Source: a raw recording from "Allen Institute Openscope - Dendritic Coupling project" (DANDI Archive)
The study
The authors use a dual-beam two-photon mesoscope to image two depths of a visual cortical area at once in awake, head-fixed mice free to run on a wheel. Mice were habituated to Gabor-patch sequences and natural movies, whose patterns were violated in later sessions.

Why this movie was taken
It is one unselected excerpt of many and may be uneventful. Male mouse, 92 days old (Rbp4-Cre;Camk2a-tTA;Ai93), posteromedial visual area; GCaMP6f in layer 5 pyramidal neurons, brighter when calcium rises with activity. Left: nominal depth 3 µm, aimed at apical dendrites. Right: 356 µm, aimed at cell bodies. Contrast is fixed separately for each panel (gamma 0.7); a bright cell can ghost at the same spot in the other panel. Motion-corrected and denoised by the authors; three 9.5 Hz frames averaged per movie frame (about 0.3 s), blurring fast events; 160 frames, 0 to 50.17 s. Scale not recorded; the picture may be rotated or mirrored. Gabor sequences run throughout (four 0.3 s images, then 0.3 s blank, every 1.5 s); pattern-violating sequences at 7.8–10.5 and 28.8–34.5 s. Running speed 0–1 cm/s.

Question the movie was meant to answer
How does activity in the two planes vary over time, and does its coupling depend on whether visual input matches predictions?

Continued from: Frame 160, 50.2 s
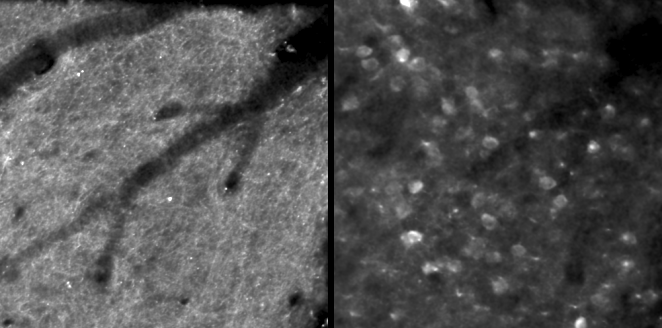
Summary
Layer 5 pyramidal neurons combine inputs to their basal dendrites near the soma and to their apical tuft near the pia. Back-propagating and dendritic spikes can link the two sites, and GCaMP6f reports the resulting calcium.

Here, activity in both planes was sparse and intermittent. Tuft branches lit in brief groups at about 1.3, 1.9–2.2, 3.5, 6.3, 11.4, 12.9–13.6, 24.3, 27.8–28.1, 35.3–35.7, 36.9 and 47.3 s, usually merging back into the felt within a second. Individual somata fired at many times, strongly at 13.6, 14.5–15.1, 23.7, 27.8 and 45.1–45.8 s, and often faded over about a second or more.

Several events coincided, notably at 1.9, 13.3–13.6, 27.8–28.1, 35.3–35.7 and 36.9 s, but no branch could be traced to its soma. Quiet periods separated the bouts. Neither violating block evoked a visible population response: one soma was prominent at 8.8 s, and only scattered branches and somata were active at 28.8–34.5 s, including two somata at 30.9 s. A soma at the field edge was still brightening at the end.

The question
The movie answers the first half partly: calcium varies in short, cell-specific bouts, and many single events appear in one plane only. Tufts dominated at 24.3 s and somata at 14.5–15.1, 20.5 and 30.9 s. Yet the amount of activity in the two planes rose and fell together within the same 0.3 s frame (correlation about 0.2–0.5, depending on threshold, after removing same-place signals that could be ghosts; chance rarely exceeds 0.2). This is population covariation, not proof of coupling inside one cell. The clearest possible pairings, at 13.6, 27.8 and 35.7 s, came during expected sequences. Inside the violating blocks, the 8.8 s soma had no visible tuft partner, and the branches and soma that both brightened at 33.1 s are an unproven pairing.

It does not answer whether prediction changes coupling. Activity was lower in both planes during the violating blocks, but blocks of the same length placed elsewhere were as quiet about one time in eight, and the difference in correlation was not consistent across thresholds. There are only two blocks, parentage is unknown, and averaging hides order within 0.3 s. In primary visual cortex, violation effects in layer 5 differed between somata and distal dendrites and changed over days, but emerged from averaging many cells and sequences (PMC10860604), so their absence by eye here is weak evidence.

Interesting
1. Separate tuft branches lit almost together with few or no matching somata in view (1.9–2.2, 6.3, 35.3–35.7 s). In primary visual cortex nearly all tuft events are also seen at the soma (PMC6974354), so parent cells outside the deeper plane, or several tufts sharing an input, are likely. The near-synchrony is fairly certain, its cause uncertain. Sparse labelling with volumetric imaging could trace parents; silencing feedback axons could test the shared input.

2. At 27.8–28.1 s long tuft branches spread from a region near an edge soma that flared in the same frames with its own dendrites lit. One cell's burst invading its whole tuft would explain this, but a second soma flared too. I am fairly sure of the timing and moderately sure of the pairing. A stack between the planes could follow the trunk and test it.

3. One edge soma fired at 25.9 and 26.8 s, closer together than one 1.5 s sequence. This could be spontaneous firing or responses to more than one image. The two rises are clear; the cause is a guess. Averaging many stimulus-aligned trials and comparing them with a grey screen would test it.

